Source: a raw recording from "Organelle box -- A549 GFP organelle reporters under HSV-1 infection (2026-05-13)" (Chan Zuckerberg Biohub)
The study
Live A549 human lung adenocarcinoma cells, each well carrying one GFP-tagged organelle marker, are filmed uninfected or infected with mCherry-tagged herpes simplex virus 1 (HSV-1) at MOI 3. The collection pairs organelle, label-free, virus and DNA images over time.

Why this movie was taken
It is one of 16 infected fields (well B3) with the LAMP1 marker; 9 uninfected fields (well A3) are the control. It was not chosen for what it shows and may be uneventful. Four panels of one field: top left, GFP-LAMP1 (lysosome marker), a maximum projection that may not span the cells' whole depth; top right, label-free phase reconstructed from brightfield, one plane; bottom left, viral mCherry, which fills infected cells, one plane; bottom right, Hoechst (DNA), one plane. Spinning-disk confocal, 0.352 µm per pixel. Eight frames, at 0, 3, 6, 9, 12, 15, 18 and 21 h after virus was added; cells can move, divide or detach unseen between frames. Fluorescence is shown at gamma 0.7 with fixed contrast, and the brightest parts can saturate. No correction for bleaching, drift or focus. Fields of one well may overlap.

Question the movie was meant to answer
Do the LAMP1 signal, cell shape, nuclei and viral mCherry change over 21 h after virus addition, and if so when and in which cells?

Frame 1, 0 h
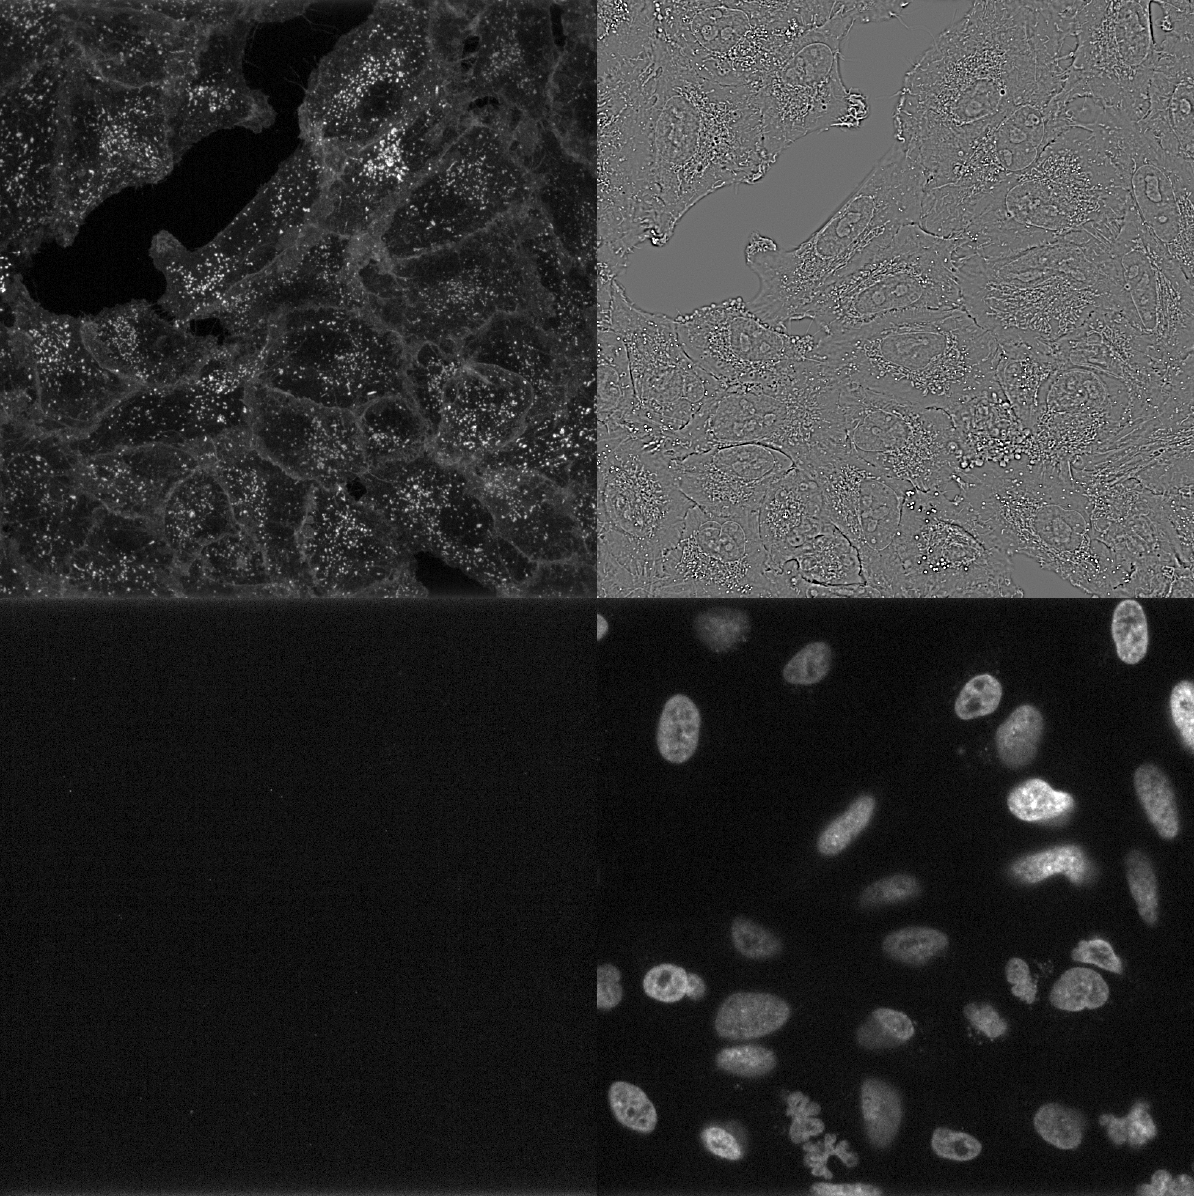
These A549 cells, epithelial-like cells from a lung tumour, form a nearly confluent sheet, and each is a potential HSV-1 host. Their lysosomes digest material delivered by endocytosis and autophagy. GFP-LAMP1, a lysosomal membrane protein, marks them as many separate puncta, scattered in some cells and clustered beside the nucleus in others. LAMP1 also faintly outlines cell borders, probably because some of the tagged protein passes through or accumulates at the plasma membrane.

HSV-1 is known to deliver its DNA to the nucleus, where it transcribes and replicates its genome, while viral proteins reorganise chromatin, membranes and cytoskeleton. The movie asks whether lysosomes, shape and nuclei change as viral mCherry appears.

At 0 h no cell shows mCherry above background, as expected before viral gene expression; this cannot say which cells have taken up virus. The cells are flat and well spread, with ruffled edges along a cell-free gap. Most nuclei are smooth ovals with dark nucleolar areas, but several are deeply lobed or fragmented-looking, and a few cells are packed with refractile vesicles or droplets. These irregularities precede any detectable viral expression, so similar features later cannot automatically be blamed on HSV-1.

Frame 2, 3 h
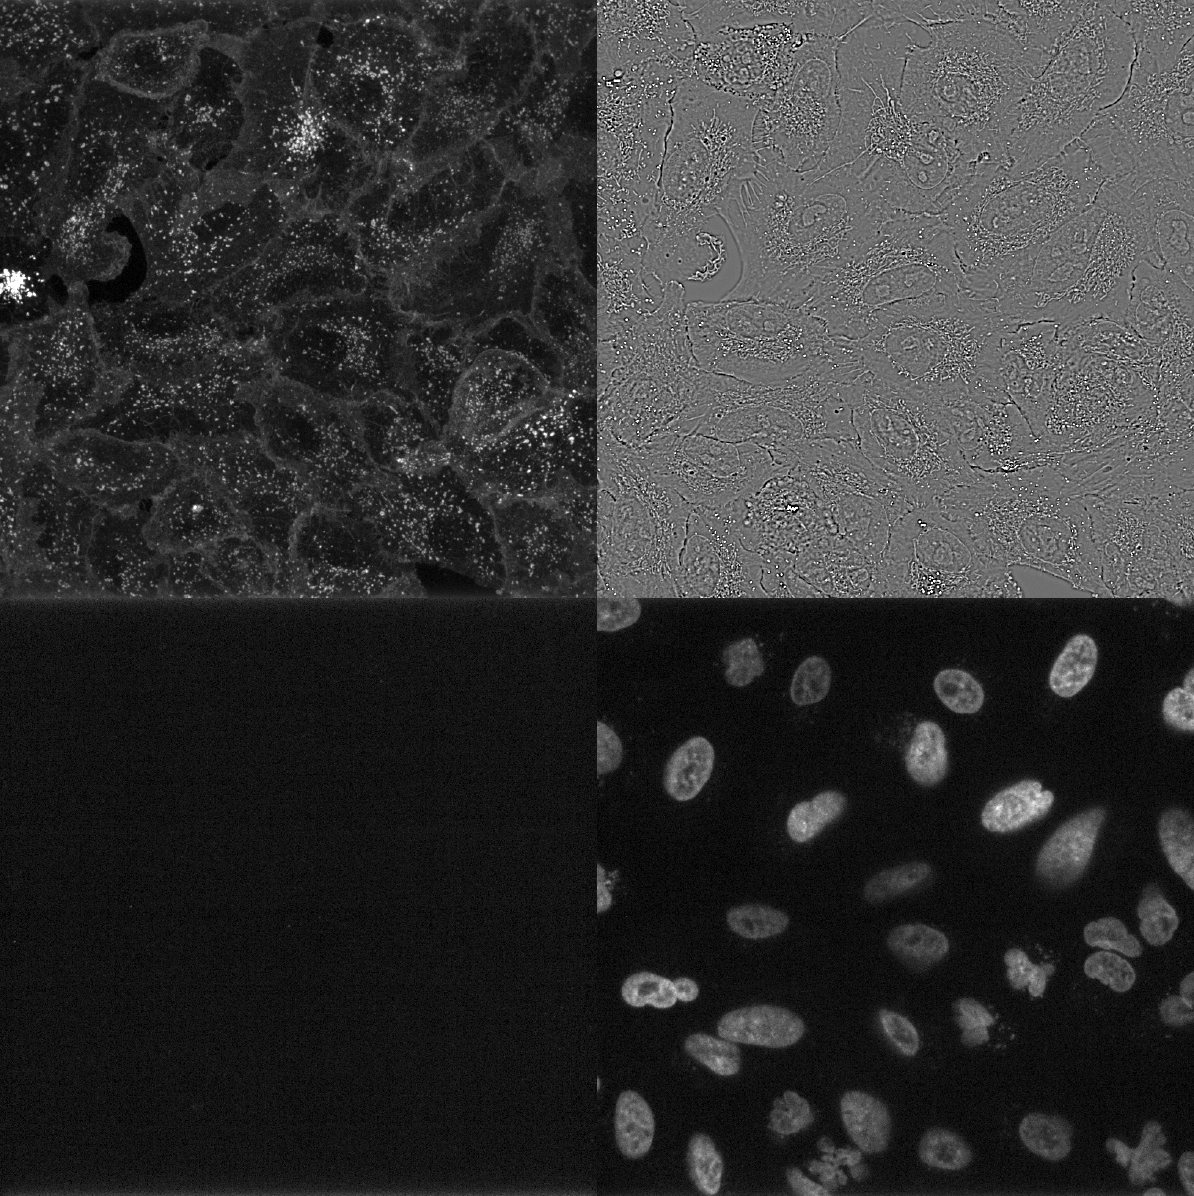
The cells are still behaving like a healthy migrating epithelial sheet: those bordering the cell-free gap have spread and moved into it, leaving only a small crescent beside one curled, ruffled edge. Such spreading needs actin-driven protrusion and fresh adhesions, so the cytoskeleton evidently still works across most of the field.

No cell shows mCherry above background. HSV-1 is known to begin transcribing its immediate-early genes within the first few hours, so infection may be under way, with too little reporter made or matured to detect.

Lysosomes remain mostly separate LAMP1 puncta. One dense cluster, already present at 0 h, has shifted toward the former gap, probably carried by its moving cell. A much brighter cluster at the field's left edge accompanies a lobed nucleus and may belong to a cell that moved in. Most nuclei remain smooth ovals with dark nucleoli, and the lobed ones persist without obvious spread, so nothing here points clearly to a viral effect.

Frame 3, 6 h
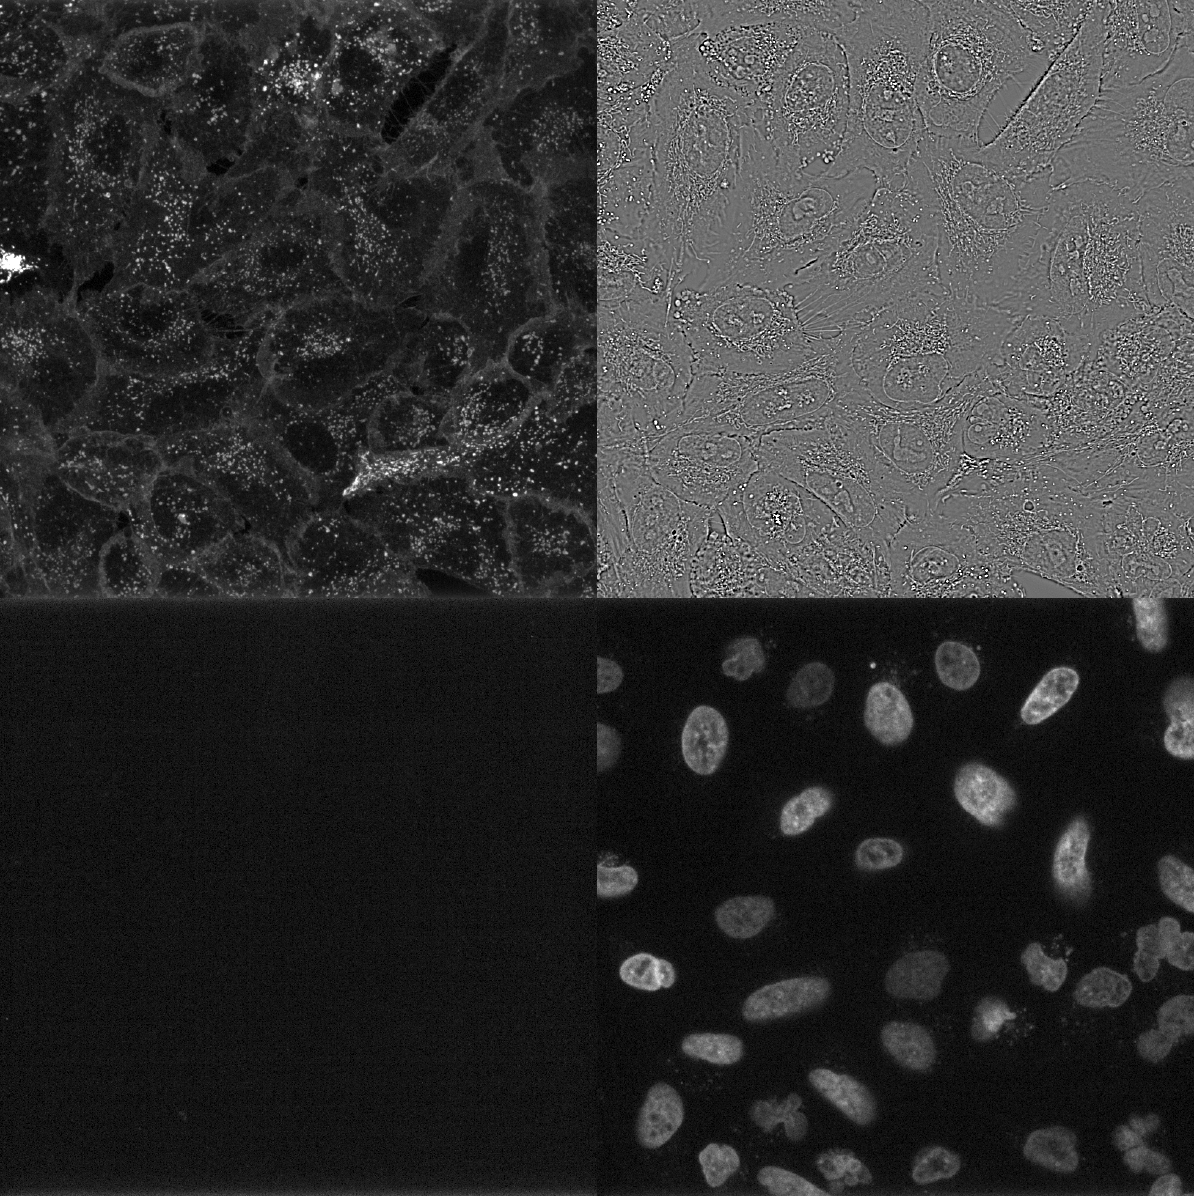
The sheet is still remodelling through cell movement: the cells around the old crescent have now nearly closed it, but neighbours have pulled apart elsewhere. A new slit runs beside an elongated cell with a sharp, straight edge, and thin LAMP1-labelled threads cross several smaller gaps. These are probably retraction fibres, membrane tethers left where cells withdraw from adhesions. Ordinary migration could cause this; early virus-driven loosening of adhesion is possible, but the frames cannot separate them.

Lysosomes remain discrete puncta in most cells. The exception is a narrow, tapered process densely filled with LAMP1, extending from a region already rich in bright lysosomes at 3 h. Narrowing of a cell's tail may have packed its lysosomes and membrane together, so this need not mean more LAMP1 was made.

No cell shows mCherry above background, so infection remains unconfirmed here. Most nuclei keep smooth outlines and nucleoli, and the lobed ones persist without clear spread.

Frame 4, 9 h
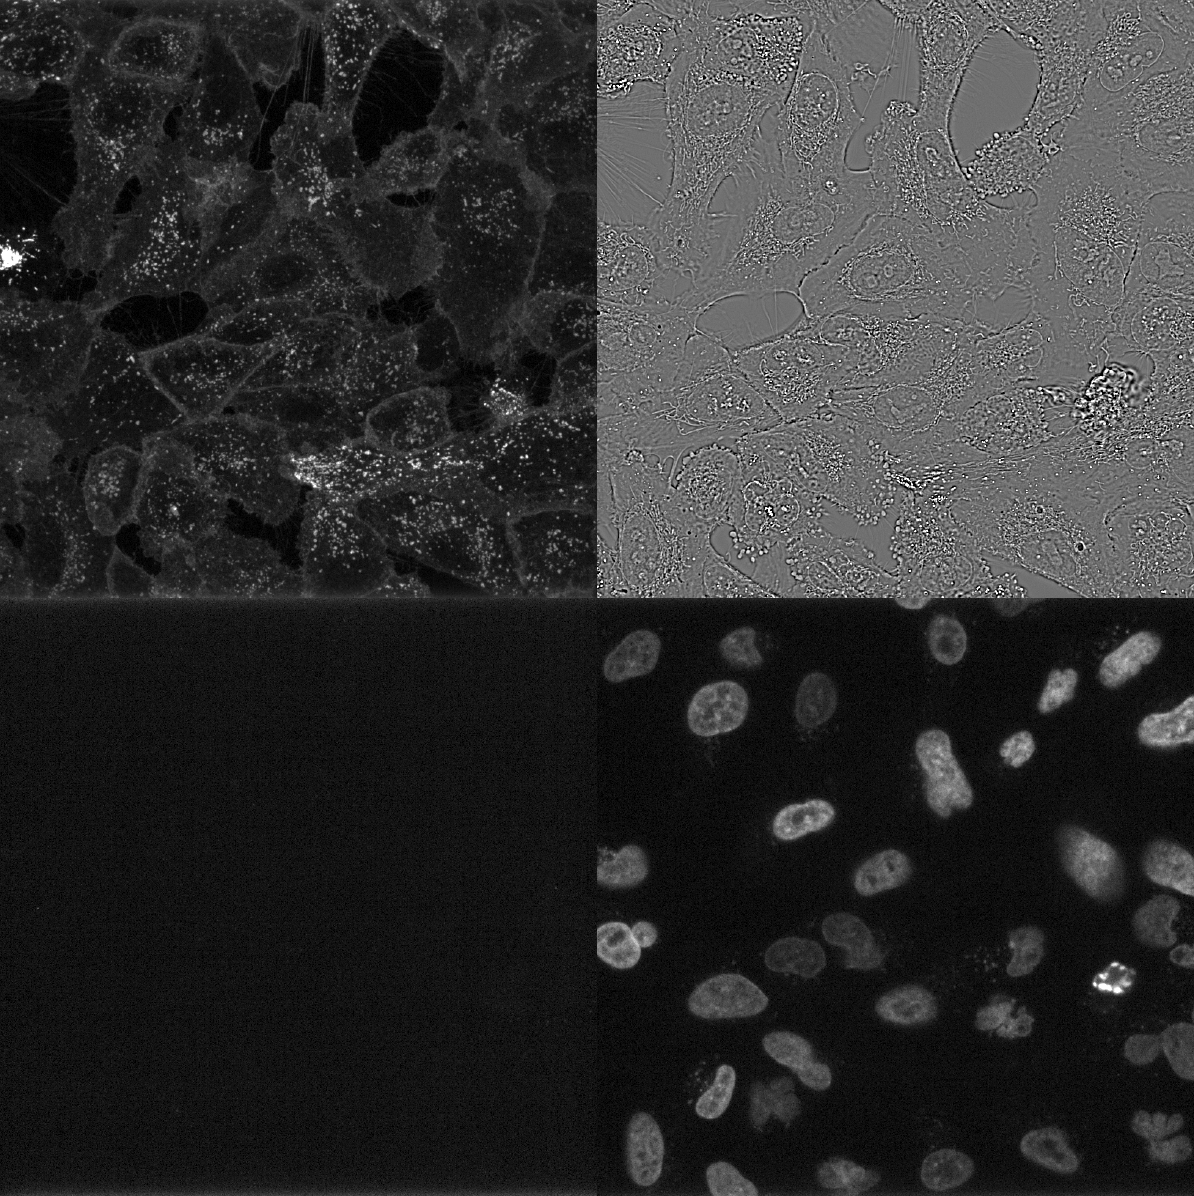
The sheet is losing cohesion: cells that closed a gap earlier now retract faster than they spread, and bare area rises from under 1% to about 7% of the field. Smooth, inward-curved edges suggest contractile actin under tension, and LAMP1-labelled retraction fibres fan across the bare areas. Three uninfected fields, which started sparser, have mostly kept filling their gaps over the same hours. An early viral effect on adhesion and cytoskeleton is therefore plausible, but with mCherry still at background it remains unproven.

One cell has rounded into a rough, refractile body amid retraction threads. Its LAMP1 is gathered into a compact cluster and its DNA condensed into intensely Hoechst-bright clumps around the nuclear edge. This resembles apoptosis more than mitosis, though infection need not be the trigger.

Two small nuclei lie near where the straight-edged cell had one. Each carries roughly half of its Hoechst signal, so they are probably daughters of an unseen division. Elsewhere lysosomes stay punctate and most nuclei keep their outlines. The LAMP1-rich process has broadened and its tip has shifted outward, which weakens my earlier narrowing-tail explanation.

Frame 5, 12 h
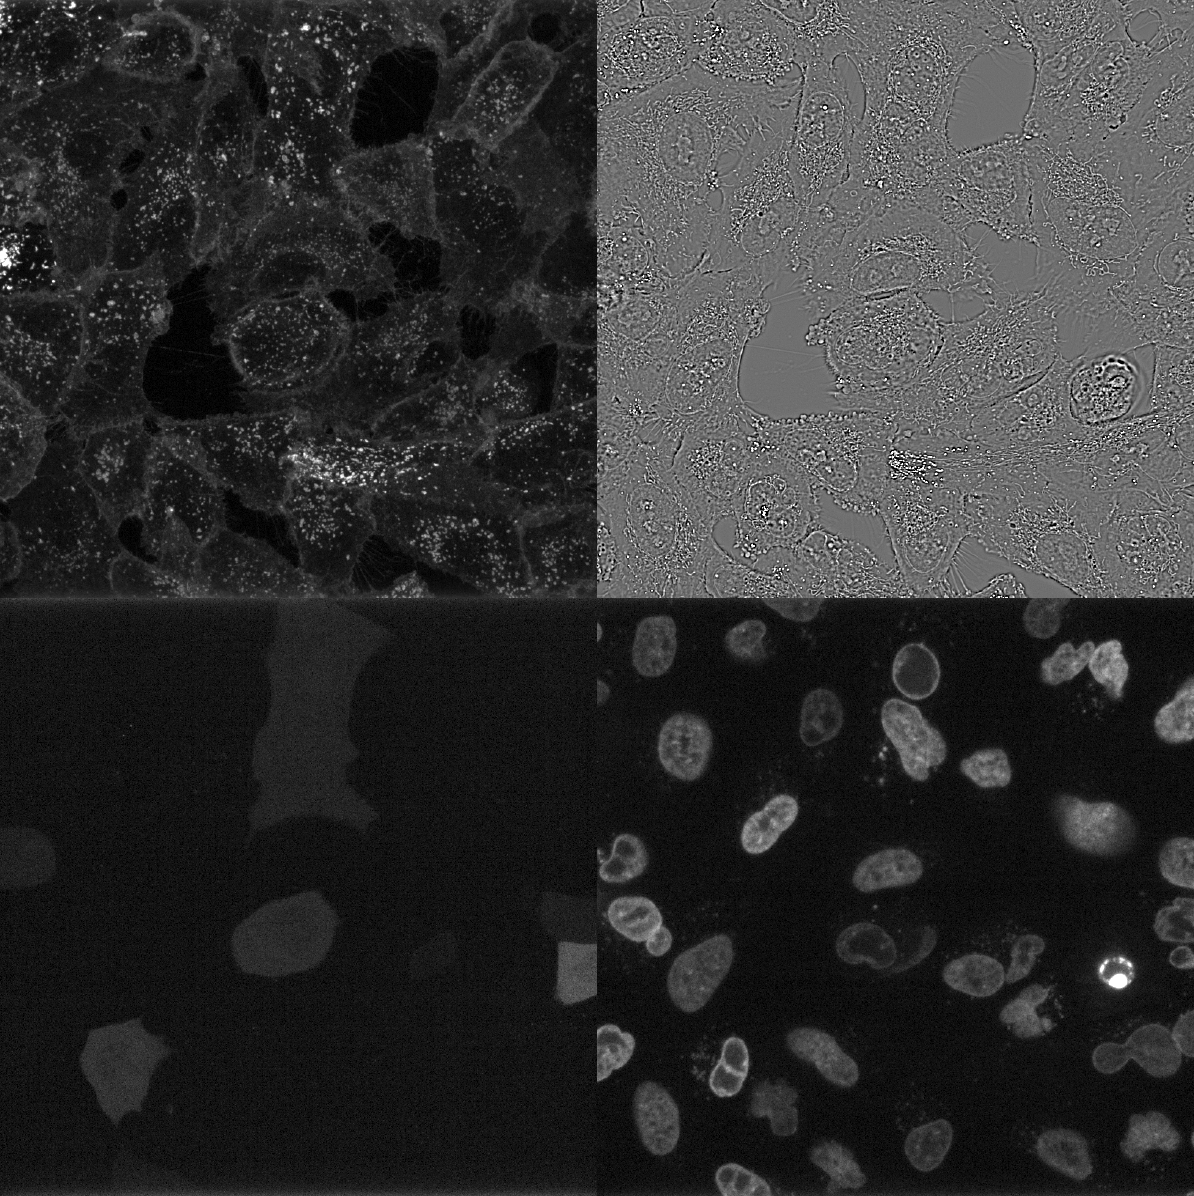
HSV-1 gene expression has become detectable: mCherry first rises above background in about eight cell territories between 9 and 12 h, covering about a tenth of the field and brightest in one at the right edge, while most cells stay negative. Such patchiness probably reflects unequal infection timing or viral dose; negative cells could still be infected.

In several positive cells, including the rounded one beside the central gap, chromatin has moved to the nuclear rim, leaving a Hoechst-poor interior. HSV-1 replication compartments are known to expand and displace host chromatin to the nuclear edge over about 6 to 12 h of infection (PMC6832731), the likeliest explanation here. An mCherry-negative cell beside the top positive territory also has a hollowing nucleus. Three uninfected fields show no nucleus of this kind at any time, so that cell is probably infected with its reporter still undetectable. The top territory contains two nuclei, suggesting possible fusion or simply two abutting infected cells.

Lysosomes remain punctate in infected cells, without a uniform LAMP1 gain or loss; the top territory has the coarsest. The dying cell's DNA has collapsed further into a rim and dense ball without visible mCherry. Total bare area is almost unchanged at about 7%: migrating cells have filled the upper-left hole as another widened centrally.

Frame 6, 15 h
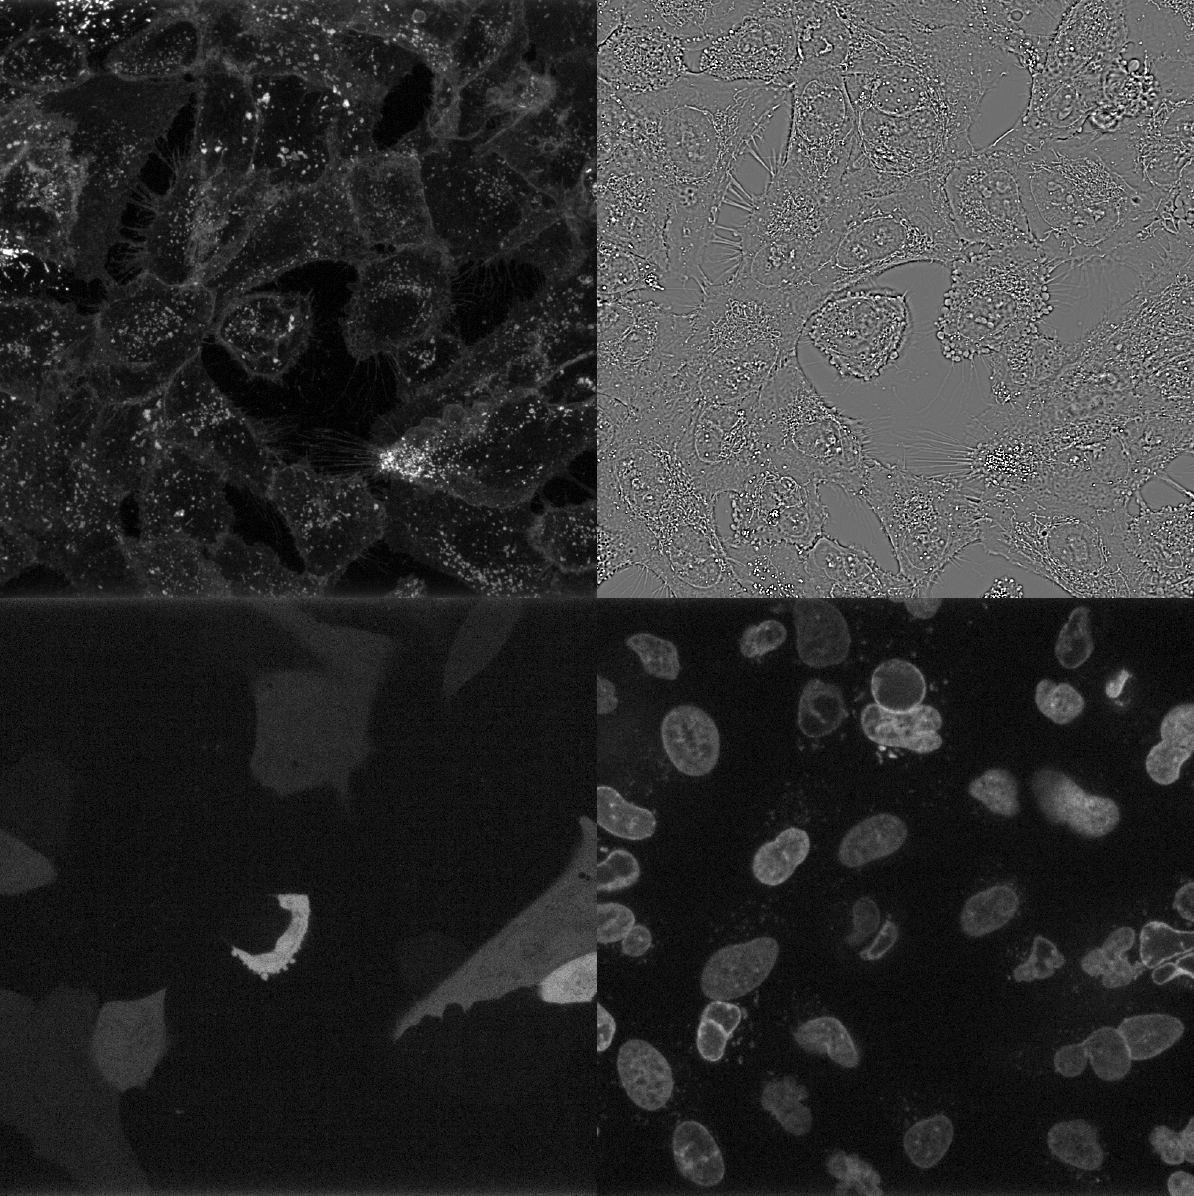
HSV-1 expression is spreading unevenly through the sheet, and the infected cells are diverging in shape. A large cell at the right has become mCherry-positive, still elongated, while more territories along the top and lower left are faintly positive.

The central positive cell has instead contracted into a much brighter, ragged crescent beside a rim-bright, flattened nucleus. A second, dimmer nucleus lies inside the rounded body but largely outside the mCherry crescent, so the infected cell may be wrapping around or overlapping a negative one. Its mCherry rose about five- to sevenfold while its area in the imaging plane fell to about half or less, so thickening may contribute but further synthesis is likely. Large nuclei at the right edge show strong chromatin margination. In the top positive territory, two nuclei now touch, favouring one binucleate cell without proving virus-induced fusion. The mCherry-negative cell beside it has a plainly hollow nucleus, so its probable infection is advancing without detectable reporter.

The LAMP1-rich process, in a cell with mCherry barely at the detection limit, has retracted about 30 µm, leaving fibres and a compact lysosome cluster; most other lysosomes stay punctate. The dying cell has left its site. A refractile body with condensed DNA near the upper right lies about 100 µm away, where a nucleus was intact at 12 h, so it is probably a second death, again without visible mCherry.

